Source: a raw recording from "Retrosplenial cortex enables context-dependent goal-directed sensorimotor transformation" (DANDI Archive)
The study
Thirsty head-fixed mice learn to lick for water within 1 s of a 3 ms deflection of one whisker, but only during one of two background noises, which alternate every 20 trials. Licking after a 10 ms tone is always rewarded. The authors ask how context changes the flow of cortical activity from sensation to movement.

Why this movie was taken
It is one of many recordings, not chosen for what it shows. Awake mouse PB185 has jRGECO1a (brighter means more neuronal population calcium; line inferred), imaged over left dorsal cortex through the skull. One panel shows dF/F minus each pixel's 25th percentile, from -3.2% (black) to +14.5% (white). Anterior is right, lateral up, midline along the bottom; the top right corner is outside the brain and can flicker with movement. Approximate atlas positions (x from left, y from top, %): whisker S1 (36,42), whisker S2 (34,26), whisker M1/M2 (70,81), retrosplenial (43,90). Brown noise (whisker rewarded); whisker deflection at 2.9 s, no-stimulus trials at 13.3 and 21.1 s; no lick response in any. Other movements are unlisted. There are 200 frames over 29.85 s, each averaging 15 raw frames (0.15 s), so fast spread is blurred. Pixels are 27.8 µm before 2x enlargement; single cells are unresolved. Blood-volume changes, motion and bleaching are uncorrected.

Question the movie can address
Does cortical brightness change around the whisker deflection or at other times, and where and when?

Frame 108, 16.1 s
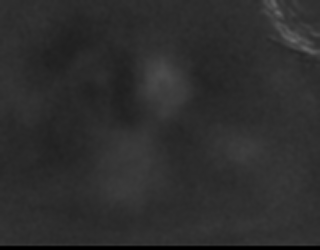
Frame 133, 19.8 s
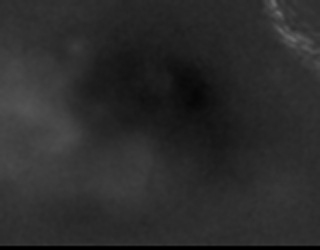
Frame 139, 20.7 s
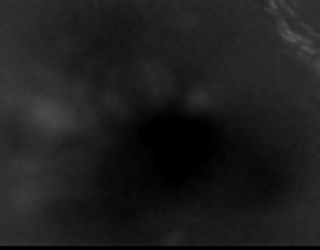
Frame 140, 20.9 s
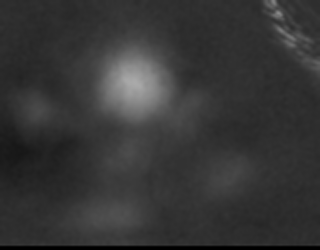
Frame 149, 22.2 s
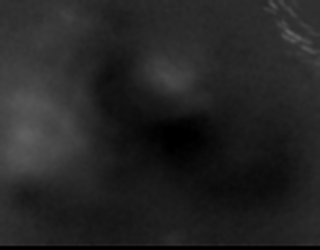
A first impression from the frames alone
A deep silence takes the same two-node sensory-frontal shape as the bursts. Seen: at 18.8 s the trough at the display floor has a large lobe over whisker and snout cortex and a second lobe in frontal cortex lateral to whisker M1/M2, while the limb tissue medial to them is less dark. The frontal lobe lies close to the patch that lit up with snout cortex at 10.1 and 22.1 s. Established: S1 and motor cortex are reciprocally connected. Inference: joint loss of firing may use the same long-range network as joint firing, so a pause in one node may remove excitation from the other, or both may lose a shared thalamic drive. Blood inflow after the 17.7 s burst could also copy the burst map, because the trough follows by about 1 s. The notes describe the trough but not its match to the burst network.

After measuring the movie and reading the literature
Cortex dims along its usual sensory-frontal link
For about half a second, calcium brightness fell together in a mouse's whisker-snout cortex and in frontal cortex near where the two areas also brighten together, as two normally correlated areas are expected to do.

Whisker and snout sensory cortex is wired to frontal motor cortex, and the two tend to rise and fall together. The first reader saw one dark frame with the outline of the bright bursts and proposed that shared silence uses the same network as shared firing.

The tests that would settle this (blood correction, unclipped full-rate frames, electrodes, silencing one node) cannot be run here. The count speaks against a special shape: snout and frontal cortex dim with limb cortex largely spared in only 2 of 18 troughs here and 6 of 63 in four calcium movies from three mice. Frame 126 just misses that cut.

The joint dip itself is real. At 18.75 s the darkest pixels form islands over whisker-snout and lateral frontal cortex. It is the deepest joint dip of the clip, lasts about 0.45 s, and comes with no unusual image motion. But the display floor hides its true depth, the islands join by -3.0%, and the frontal one lies 0.2-0.3 mm from the burst patch. The map mirrors three bursts moderately (r=0.60-0.69) and the named 22.1 s burst not at all (0.02), while dips with other outlines mirror the 10.2 s burst equally well. Averaging 15 frames may have merged successive dips.

Ordinary correlation is enough. Maps from the highest and lowest whisker S1 frames mirror at r=0.77-0.88 in 4 of 4 calcium movies, and an artificial sign-symmetric signal with the same correlations gives 0.72-0.88. Even the calcium-insensitive control mirrors, in a whole-field vessel pattern. In this movie dips are broader than bursts, against the claimed sameness, but this fails with size-matched bursts and in 3 of 3 other movies.

Blood is unlikely to make the fast dip: S1 falls 2.5% in one frame, against at most about 1.4% in one tdTomato mouse. Taller bursts did precede deeper later minima (r=-0.52, n=14), partly a filter effect, so a slower blood component remains possible.

Seen: joint dimming. Inferred: reduced firing; published recordings pair fast orofacial dimming with less tjM1 spiking (PMC8285666). Untested: silence, and whether a cortical link, the thalamus, movement or arousal causes it.

The source paper already maps spontaneous correlations among these areas, pooling rises and dips. Verdict: a real joint dip, ordinary, overstated as a copy of the burst.

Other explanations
Probabilities overlap.
1. Blood inflow after the 17.7 s burst as main cause: about 0.07. For: burst height v later minimum r=-0.52, n=14; later minimum -1.84 v -1.43 at any time, though the high-pass filter itself makes dips after bursts. Against: S1 falls about 2.5% in one 0.15 s frame and jaw S1 recovers at least 1.4% in the next, while tdTomato's steepest drop is about 1.37% a frame, over whole field and vessels, lag-1 autocorrelation 0.87 v 0.41; the burst-triggered mean shows no clear dip at 1 s. One control mouse only; a slow blood component beneath is not excluded.
2. Local OFF period (sleep-like silence): about 0.1. For: fast, focal. Against or missing: no electrodes; the zero is the 25th percentile, not zero firing.
3. Passing or merging dips blurred into two lobes by averaging: about 0.15. For: frames 125-127 differ, islands join at -3.0%, snout-leads-frontal r=0.35 v 0.01 in reverse. Against: another mouse shows no snout lead (rec_16213907: 0.49 v 0.47). The leads in the other two movies (0.46 v 0.28; 0.46 v 0.25) agree with it.
4. Motion or light: about 0.03. Edge texture quiet, not whole-field.
Could processing produce it? Averaging 15 frames can merge successive dips, the display floor sharpens the two-lobe outline, and subtracting the 25th percentile sets the zero; my high-pass can add dips after bursts. None would create a raw 2.5% fall in one frame.

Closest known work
Nearest: PMC13313688 (opened passages, source): same areas, indicator and spontaneous seed correlations; does not, in passages read, split dips from bursts.
PMC8285666 (opened passages): wide-field RCaMP with tdTomato controls and electrophysiology; whisker-evoked rapid deactivation of tongue/jaw S1 and M1 with reduced tjM1 firing. Differs: evoked, trained delay task, whisker S1 excited rather than dimmed.
PMC5328594 (opened passages): wide-field spontaneous motifs, seed maps attributed to intracortical projections, thalamic spikes linked to cycles of cortical inhibition/excitation. Differs: spike-triggered.
PMC9876570 (opened passages): awake deactivation around hippocampal ripples, strongest in retrosplenial cortex. Differs: voltage, other map.
PMC5174115, PMC5401891 (opened passages): slow UP/DOWN activity across cortical networks, mostly sleep or anaesthesia.
PMC6632233: could not be opened; title only. PMC12948315: abstract opening only.
Left as new: at most a separate spontaneous-dip map, which adds nothing beyond the correlations here.

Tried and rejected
Limb-sparing score failed to single out frame 126. A first burst-v-trough permutation mixed signs and gave near-zero denominators; its p values (0.93-1.0) are invalid and were replaced in a check. Snout-first order: leads in 3 of 4 calcium movies at 0.15 s, not in the fourth, and indicator decay was not modelled, so not claimed. Blood rebound: checks. My first draft said clipping might explain broader troughs; only 2 of 18 were clipped and removing them did not matter. Laser movie not opened because the laser confounds spontaneous dips.

